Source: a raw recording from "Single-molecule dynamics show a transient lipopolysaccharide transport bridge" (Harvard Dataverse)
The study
The authors label one subunit at a time of the machine that carries LPS from the inner to the outer membrane (LptA, B, C, D or E) and film single molecules in bacteria, inferred to be live Escherichia coli. Fast movies (0.1 s per frame) are for tracking; slower ones are for spot lifetimes.

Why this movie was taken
It is one of many tracking recordings, an uninduced control for cells in which arabinose induces extra wild-type LptC. Yellow to white: labelled LptB, the cytoplasmic ATPase of the inner-membrane complex (tag and dye unknown). Blue: cell bodies from one phase-contrast still taken about 24 s earlier, repeated in every frame; it cannot show change and may be offset. TIRF lights only the cell side next to the coverslip. No stimulus. 150 frames, 0.10 s apart, 0-15.2 s of a 51 s recording; 30.7 µm crop, 0.080 µm per pixel. Smoothed, background-subtracted, fixed contrast; no bleach or drift correction. Spots may vanish by bleaching, blinking or leaving the lit zone, and some may be dye on the glass. Brightness and spot counts cannot be compared between movies.

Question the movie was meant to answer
How do LptB spots behave in cells without induced extra LptC, and how mobile are they, for comparison with induced cells?

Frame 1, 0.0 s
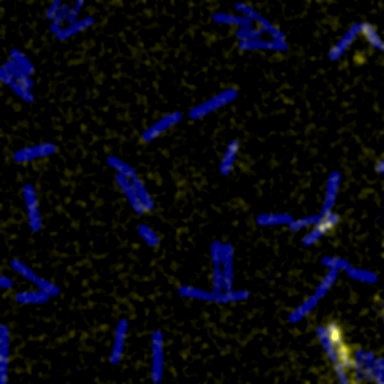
LPS is made at the inner membrane of these rod-shaped cells and must cross the periplasm to reach the outer surface. From other work, an LptB dimer in the cytoplasm hydrolyses ATP to drive LptF and LptG, which extract LPS from the inner membrane. LPS then passes through LptC and a periplasmic bridge containing LptA to LptD-LptE in the outer membrane. LptB therefore reports on the inner-membrane engine. An engine not joined to a bridge should diffuse in the membrane, while one tethered to the outer membrane should be nearly stationary, so mobility may report bridge assembly. Without arabinose, LptC should stay near its native level, giving the baseline for cells with extra LptC.

At this moment, detectable LptB is confined to a few cells. Two neighbouring spots lie on one rod where several cells meet, and a fainter patch sits near the end of another. Much stronger signal runs along a rod-like track beside an outlined cell, probably many molecules in one cell that is misaligned with the earlier still, though a damaged, dye-filled cell is possible. Most cells show nothing clearly above background, which probably reflects sparse labelling rather than absent LptB. An isolated faint spot outside any cell may be dye on the glass. One frame cannot yet separate tethered from diffusing complexes.

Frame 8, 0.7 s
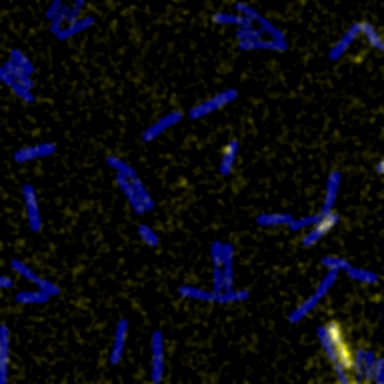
LptB stays local over this first 0.7 s. In the short isolated cell, a spot persists near one end and shifts by roughly 0.5 µm, without travelling the cell's length. On the rod where several cells meet, the two spots repeatedly merge and separate over about half a micrometre. Because they overlap, this could be two slowly moving complexes or simply photon noise. Confined or slow membrane diffusion would fit both cells, as would complexes held by bridges with some localisation error. So short a window cannot tell these apart, but it argues against LptB moving freely in the cytoplasm, which would blur within one exposure.

In the brightly labelled cell, LptB keeps two concentrations along the rod. Their relative brightness fluctuates, but the gap between them never fills in, so this crowded population keeps its layout. Signal where two cells meet end to end brightens briefly and then weakens; bleaching, blinking or leaving the lit zone could explain the loss, so it does not show release from the machine.

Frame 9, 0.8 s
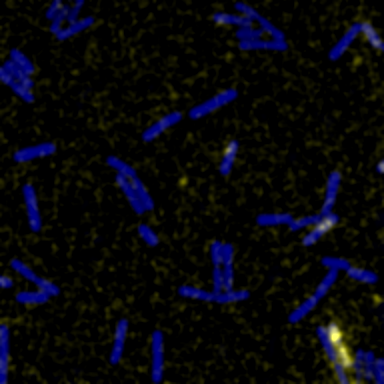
LptB keeps its place over this single 0.1 s step, so neither tethering nor free membrane diffusion is ruled out. In the short isolated cell, the spot stays near the same end and moves by less than 0.1 µm, within localisation error for so dim a signal. In other work, E. coli inner-membrane proteins diffuse at about 0.13-0.4 µm²/s (PMC4276291). A large complex at a cautious 0.1 µm²/s would move only about 0.2 µm in this time, so a small step does not show that it is attached to a bridge. On the rod where cells meet, LptB dims slightly and again resolves into two close maxima on the same stretch of cell, repeating the earlier fluctuation.

In the brightly labelled cell, LptB keeps its two concentrations, now with the one at the end brighter than the other. The places stay the same while their balance shifts, which fits blinking, photon noise or small movements within a crowded population rather than a redistribution along the cell.

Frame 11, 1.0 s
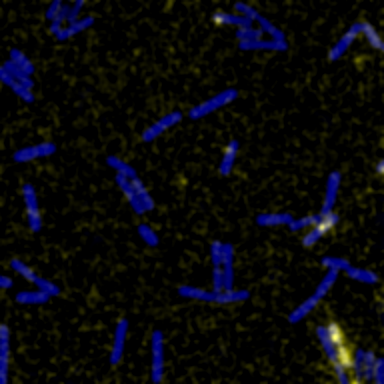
LptB becomes a compact, bright spot at the tip of one rod in the upper cell cluster, where it was only a faint patch at 0.8 s. It is sharp by 0.9 s and still there at 1.0 s, within about 0.15 µm. One complex slowing down or moving deeper into the lit zone would fit, as would a second molecule arriving or a dye recovering from a blink. Two frames at a curved pole, where movement is foreshortened, cannot show that it has docked onto a bridge.

On the rod where cells meet, LptB again shows two close maxima, then one dominant spot with a fainter shoulder, all on the same stretch of membrane. About a second of such confinement makes fast diffusion along this cell less likely, but leaves slow diffusion and tethering open. LptB dims in place in the short cell, probably from blinking or noise. The brightly labelled cell keeps the same two concentrations, so its LptB shows no net movement along the rod.

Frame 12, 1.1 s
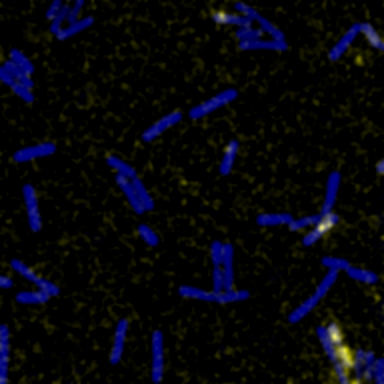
LptB in the upper cluster now looks mobile. At the rod tip, its compact spot becomes broader and its centre moves about 0.4 µm, partly inward along the cell and partly across it. A complex at 0.1 µm²/s would typically step about 0.2 µm, so the spot's brief sharpness at 0.9-1.0 s is no evidence for docking. Two overlapping molecules could exaggerate the change.

Elsewhere LptB remains on the same stretches of membrane over this 0.1 s step, with no clear release or long-range movement. Where cells meet, LptB keeps a dominant spot and a fainter shoulder in almost the same positions as at 1.0 s. This adds to the case for slow or confined complexes there, but cannot show attachment to a bridge. In the short cell, LptB stays dim near the same end. The brightly labelled cell keeps its two concentrations, with small changes in their balance.

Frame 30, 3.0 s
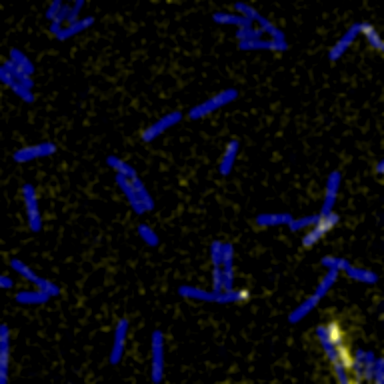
LptB now shows contrasting behaviour in different cells. On the rod lying across the base of two parallel cells, a compact LptB spot appears at one pole between 2.0 and 2.3 s and stays within about 0.1 µm from 2.4 to 3.0 s. A complex diffusing at 0.1 µm²/s would typically move about 0.5 µm in that time, so slow movement or tethering to a bridge is favoured. Polar foreshortening or dye stuck beside the cell could also explain it. Its sudden appearance probably reflects blink recovery or entry into the lit zone, not docking.

Where cells meet, LptB dims by about a quarter after 1.6 s, but its maximum stays on the same part of the rod, so the earlier case for confinement holds; bleaching of one of several molecules would fit. In the short cell, LptB disappears at 1.8-1.9 s and then settles at a little over half its earlier brightness near the same end, as if one of two molecules had been lost. The upper-cluster LptB spot vanishes at 1.4 s without a visible departure path, so bleaching, blinking or leaving the lit zone remain possible.

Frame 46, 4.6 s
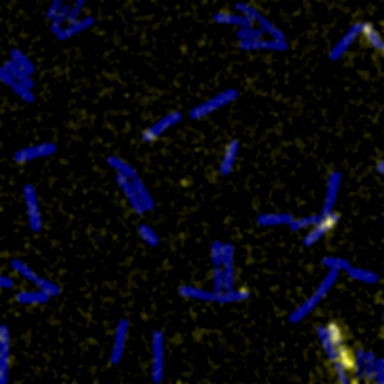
LptB still shows two kinds of behaviour. At the pole of the rod crossing the base of the parallel cells, LptB drops in one step at 3.1 s to a little over half its brightness, and its centre shifts about 0.25 µm. It then holds within about 0.2 µm until 4.6 s. A complex diffusing at 0.1 µm²/s would typically move about 0.8 µm in that time, so the case for tethering or very slow movement grows. Loss of one of two neighbouring dyes would explain the drop and the shift together, though one complex moving to a dimmer place could too. Stuck dye remains possible: a faint spot outside any cell also keeps its place.

Where cells meet, LptB brightens near the crowded end from about 3.4 s, while the concentration about half a micrometre further along hardly changes. This fits another molecule arriving or lighting up beside a nearly fixed one better than a whole population gathering. At the lower pole of an isolated rod, LptB appears, fades and returns, probably by blinking or by moving around the pole. LptB also flashes briefly near the upper-cluster rod tip at 4.4 s.

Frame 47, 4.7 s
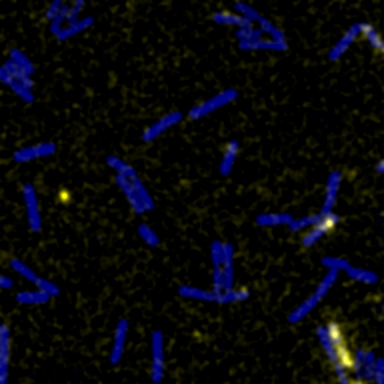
LptB inside the cells barely changes over this 0.1 s. The most striking new signal, a compact, bright spot, lies in open space more than 2 µm from the nearest outlined rod. That is further than the roughly 1 µm mismatch seen at the brightly labelled cell, so it is probably not a membrane complex in a displaced cell. Free dye or labelled debris landing on the glass would fit, as would a stuck dye leaving a dark state or a one-frame camera event. It shows that a sudden, sharp spot need not mean LptB docking onto a bridge.

At the lower pole of the isolated rod, LptB nearly vanishes again, with no visible path along the cell, so blinking, noise or leaving the lit zone remains likely. Where cells meet, LptB tightens slightly around the position it held at 4.6 s. LptB at the pole of the rod across the parallel cells stays put but dim, and one more frame adds little to the case for tethering.

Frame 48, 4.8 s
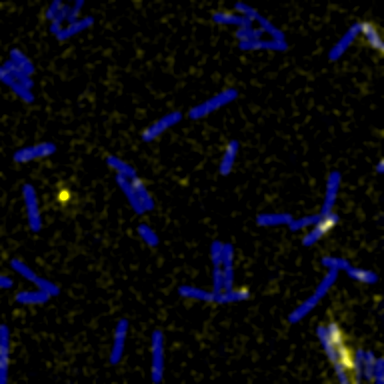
LptB remains on the same stretch of the rod where cells meet, but its compact spot lengthens along the cell into two close maxima about half a micrometre apart. One complex would typically diffuse about 0.2 µm in 0.1 s at 0.1 µm²/s, so this probably reflects two or more complexes being resolved again, by slow movement, blinking or noise. It does not show a bridge breaking.

At the pole of the rod across the parallel cells, LptB brightens slightly in place. Partial recovery fits blinking or changing illumination and weakens, without excluding, the idea that one of two dyes had bleached for good. The signal sits at the edge of the outline, so stuck dye remains possible.

LptB also appears faintly in the right-hand rod of the T-shaped group, probably through blink recovery or entry into the lit zone, though one frame may be noise. The bright spot in open space persists within about 0.1 µm and strengthens, so the one-frame camera event suggested at 4.7 s is now unlikely; dye stuck to the glass fits better.

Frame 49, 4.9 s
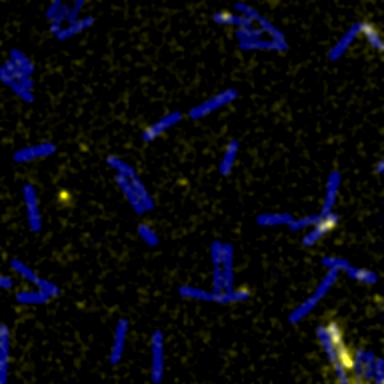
LptB reappears as a compact spot near the tip of a rod projecting from an upper cluster, where only a faint patch was detectable at 4.8 s. This is probably the same rod that showed the brief spot at 0.9-1.3 s, but LptB now lies about half a micrometre further inward along the cell. A mobile complex whose dye blinks would fit, and so would a different molecule diffusing into the lit zone, since no path between the two appearances can be followed. Tethering at one fixed site fits less well.

In the right-hand rod of the T-shaped group, LptB stays within about 0.1 µm, making a single-frame noise peak less likely, though two frames say little about tethering. Where cells meet, LptB closes from two maxima into one, so the separation at 4.8 s was transient. A faint signal in the paired central cells disappears without a visible path, probably by blinking or noise.

The spot in open space dims without moving, as expected of dye stuck to the glass that blinks or has partly bleached.

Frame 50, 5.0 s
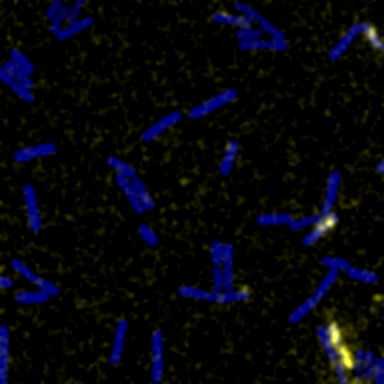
LptB in the end-to-end pair steps about half a micrometre along one cell, away from the junction, within this single 0.1 s interval. That is more than twice the step expected at 0.1 µm²/s, so it points to a mobile complex, although in so densely labelled a cell a second molecule lighting up could mimic it.

Other LptB spots go dark and leave no followable path. In the right-hand rod of the T-shaped group, LptB disappears after about two frames, too short a visit to judge tethering. At the tip of the upper-cluster rod, LptB fades to a faint remnant. A weak signal lies about 1.4 µm further along, but that is far beyond a typical step, so this is probably noise or a different molecule.

The bright spot in open space also vanishes completely, after about 0.3 s. Bleaching, blinking or detachment of dye briefly held on the glass would all fit. With no cell there, it shows that sudden loss need not mean release from a bridge.

LptB persists where cells meet, as a dominant spot with a shoulder, and stays dim at the pole of the rod across the parallel cells. These longer-lasting signals remain the better evidence for slow or tethered complexes.

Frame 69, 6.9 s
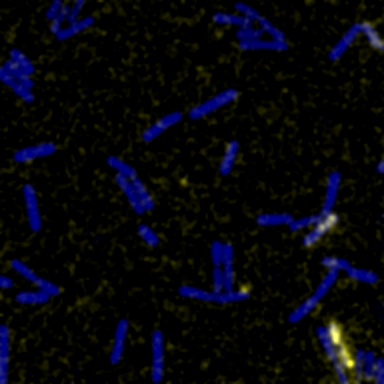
LptB at the pole of the rod across the parallel cells switches from nearly fixed to mobile. It brightens and stays within about 0.2 µm at 5.2-5.8 s, is dark at 5.9-6.0 s, and returns by 6.2 s almost 0.5 µm further inward, then drifts back towards the pole by 6.9 s. Its recovered brightness argues against one dye having permanently bleached at 3.1 s. One dye stuck to the glass could explain the earlier stay but not this drift, so at least the later signal is probably a membrane complex, perhaps a different molecule from the first.

LptB also moves elsewhere. In the end-to-end pair, a spot near the junction at 5.0-5.1 s is followed at 5.6-5.8 s by one about 1.3 µm further along the same cell; a single diffusing complex would fit, though several molecules there overlap. In the T-shaped group, LptB appears on the crossing rod at 5.9-6.4 s and, after a dim interval, lies nearer that rod's tip at 6.9 s. Where cells meet, LptB dims abruptly at 5.1 s to two concentrations nearly 1 µm apart that then keep their places, with a weak signal towards the far end; loss of one molecule near the crowded end fits better than renewed spreading.

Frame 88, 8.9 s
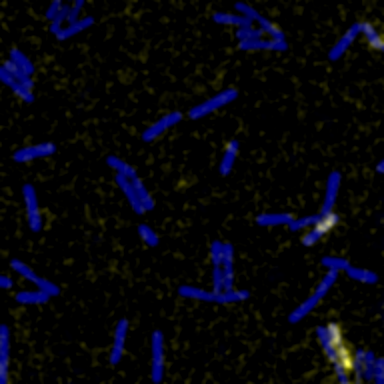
LptB moves to a cell pole and lingers there, in the T-shaped group of three rods below the cells that meet. From 6.9 to 7.4 s the spot travels about 0.6 µm along the crossing rod to its tip in small successive steps, so it can be followed as one complex. A complex diffusing at 0.1-0.2 µm²/s would typically cover about 0.45-0.6 µm in that time, so it behaves as an untethered engine should. It then wanders within about 0.45 µm of the tip until 8.1 s, which fits a molecule confined by the end of the cell as well as brief tethering. It is gone by 8.2 s, flickers faintly at the tip at 8.5 s, and leaves no visible path, so bleaching, blinking or leaving the lit zone remain possible.

At the pole of the rod across the parallel cells, LptB weakens, returns faintly at 7.5 s, and is undetected from 8.0 to 8.8 s. Bleaching is possible, but its earlier recovery makes a longer dark state plausible. Where cells meet, LptB keeps the same two concentrations near the crowded end, with a weak signal towards the far end, probably slow or tethered complexes beside a few mobile ones.

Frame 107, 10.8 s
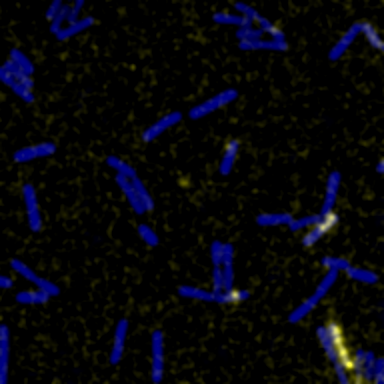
LptB near the pole of the rod across the parallel cells now visibly moves. A dim signal returns by 9.1 s and stays within about 0.4 µm until 10.5 s. Between 10.5 and 10.8 s it travels about 0.6 µm inward along the cell in three successive steps of about 0.2-0.25 µm, brightening as it goes. The unbroken path makes a single diffusing complex much more likely than a second molecule lighting up, and excludes stuck dye for this signal. The brightening fits a complex leaving the curved pole for the better-lit flank. The return makes the bleaching considered at 8.9 s less likely, though a new molecule could have replaced the first.

In the isolated rod, LptB flickers at the pole at 9.1-9.9 s and lies about 0.7 µm further along at 10.4 s; a mobile complex would fit, though it cannot be followed in between. Where cells meet, LptB keeps its two concentrations, and their changing balance is no evidence of molecules crossing between them. In the short cell, LptB holds one place within about 0.1 µm, fluctuating no more than a dye outside the cells does. It could be tethered to a bridge or stuck to the glass.

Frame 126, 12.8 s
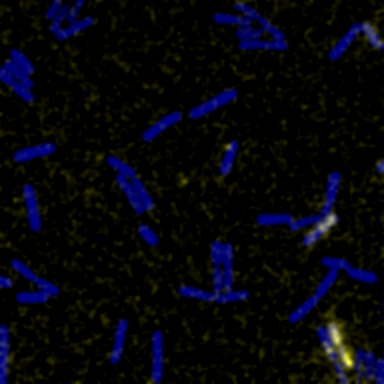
LptB on the rod across the parallel cells finishes its run and goes dark. The spot moves a further 0.25 µm or so inward by 10.9 s, pauses at 11.0 s, steps back by about as much at 11.1 s, and is undetected from 11.2 to 12.8 s. Moving in and then back is what a diffusing complex does, so this weakens any reading of the inward site as a docking place. The loss has no departure path and probably reflects bleaching, blinking or leaving the lit zone, rather than release from a bridge.

Where cells meet, LptB still occupies two places near the crowded end, with a weak signal towards the far end. Their brightness varies, but neither place shifts, which fits two slow or tethered groups better than a population that spreads and regathers. In the short cell, LptB again stays within about 0.1 µm. Such lasting immobility is hard to reconcile with free diffusion, but a dye outside the cells keeps its place just as well, so attachment to a bridge is not established.

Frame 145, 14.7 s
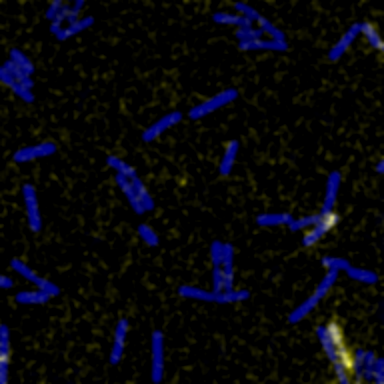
Where cells meet, LptB loses one of its two concentrations between 13.7 and 14.0 s, and it does not return by 14.7 s. That concentration had kept its place and brightness since the start, so one or a few nearly fixed complexes probably bleached or left the lit zone. The remaining LptB at the crowded end looks compact because its neighbour is gone, not because molecules gathered. A weak signal towards the rod's far end strengthens from about 13 s, probably from other, more mobile complexes.

Elsewhere LptB moves. In the end-to-end pair, a spot near the junction wanders over about 0.6 µm from 13.5 to 14.2 s and is undetected at 14.3 s. On the rod across the parallel cells, LptB is visible from 13.5 to 13.8 s and shifts about 0.45 µm towards the pole; it lies near one parallel cell's base, so which cell owns it is uncertain. In the isolated rod of the central pair, a spot near the end facing its neighbour shifts about 0.3 µm at 14.3-14.5 s before vanishing. A complex diffusing at 0.1 µm²/s would typically move about 0.3-0.5 µm over such intervals, so these visits look mobile rather than tethered.

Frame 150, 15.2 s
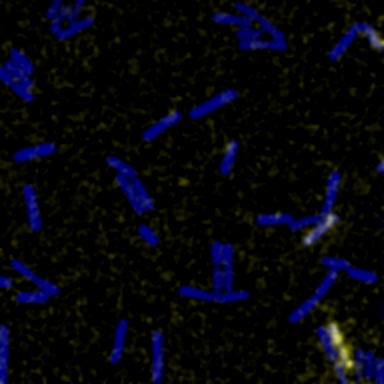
LptB on the rod where cells meet now occupies both ends at once. The crowded-end spot is compact until 15.0 s, then dims and spreads, while a weaker signal about 2 µm away at the far pole persists and by 15.2 s is nearly as bright. A complex diffusing at 0.1 µm²/s would typically move only about 0.3 µm in 0.2 s, so these are probably separate molecules, with the crowded-end ones bleaching, blinking or rearranging rather than crossing the cell.

In the short cell, LptB stays at its usual place to the end. In a rod at the field's edge, a spot holds within about 0.25 µm until 14.9 s and is gone by 15.1 s, while a stuck dye outside any cell also keeps its place.

Overall, without induced LptC, LptB shows both behaviours expected of its engine: a few nearly fixed signals lasting many seconds, and briefer spots that travel about half a micrometre or more along a cell within half a second. Tethered and diffusing complexes are the likely explanation, with stuck dye a rival for the fixed ones. Tracks from many cells must set the baseline for comparison with induced cells.

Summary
From other work, LptB hydrolyses ATP at the inner membrane to power LPS extraction by LptF and LptG. LPS then crosses a LptC-LptA bridge to the outer membrane, so a bridged engine should be nearly still and an unbridged one should diffuse. In this movie, LptB was detected mainly in a few cells and showed both behaviours. In the short cell it held one place within about 0.1 µm from 2.2 to 15.2 s. Where cells meet, one concentration kept its place until it was lost at 13.7-14.0 s. At the pole of the rod across the parallel cells LptB was nearly fixed at 2.4-5.8 s, apart from a small shift when its brightness changed, but mobile from 6.2 s, and ran inward about 0.6 µm at 10.5-10.8 s. In the T-shaped group it travelled about 0.6 µm to a rod tip at 6.9-7.4 s. Most losses had no visible path, so they probably reflect bleaching, blinking or leaving the lit zone, not release from a bridge.

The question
Partly. Without induced LptC, some LptB spots are nearly immobile and others clearly move. Immobile ones (the short cell, the base-rod pole at 2.4-5.8 s, one place where cells meet) move far less than expected at 0.1 µm²/s, below the 0.13-0.4 µm²/s reported for inner-membrane proteins (PMC4276291). Mobile ones (base rod at 10.5-11.1 and 13.5-13.8 s, T-shaped group at 6.9-7.4 s, end-to-end pair at 13.5-14.2 s, upper-cluster tip at 0.9-1.3 s) step about 0.15-0.25 µm per 0.1 s, as membrane diffusion predicts. A tethered and a diffusing pool are therefore likely, but a dye outside the cells is as still as the short-cell spot, so stuck dye is not excluded there. Too few tracks were seen to give proportions or diffusion coefficients. With no induced cells here, the effect of extra LptC is untested.

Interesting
1. A few cells keep far more LptB signal than their neighbours from 0.0 to 15.2 s, and the brightest keeps two concentrations throughout. This could reflect uneven expression, dye entry or membrane damage. The difference is clear, its cause unknown. Measuring total LptB, dye uptake and a viability stain in the same cells would separate these.

2. LptB at poles is not always held there: on the base rod it leaves the pole (10.5-10.8 s), and in the T-shaped group it arrives and lingers (6.9-8.1 s). Switching between tethered and free engines could produce this, but so could diffusion slowed in appearance by the curved cell end. The movement is clear, the switching uncertain. Many tracks, with a freely diffusing membrane protein as control, would test it.

3. Where cells meet, one LptB concentration stays put for nearly 14 s and is then lost within about 0.3 s (13.7-14.0 s). One or a few bridged complexes bleaching would fit, as would dye stuck under the cell. The loss is clear, its cause is not. Slower imaging, with less bleaching, and fixed cells would separate bridge lifetime from dye lifetime.

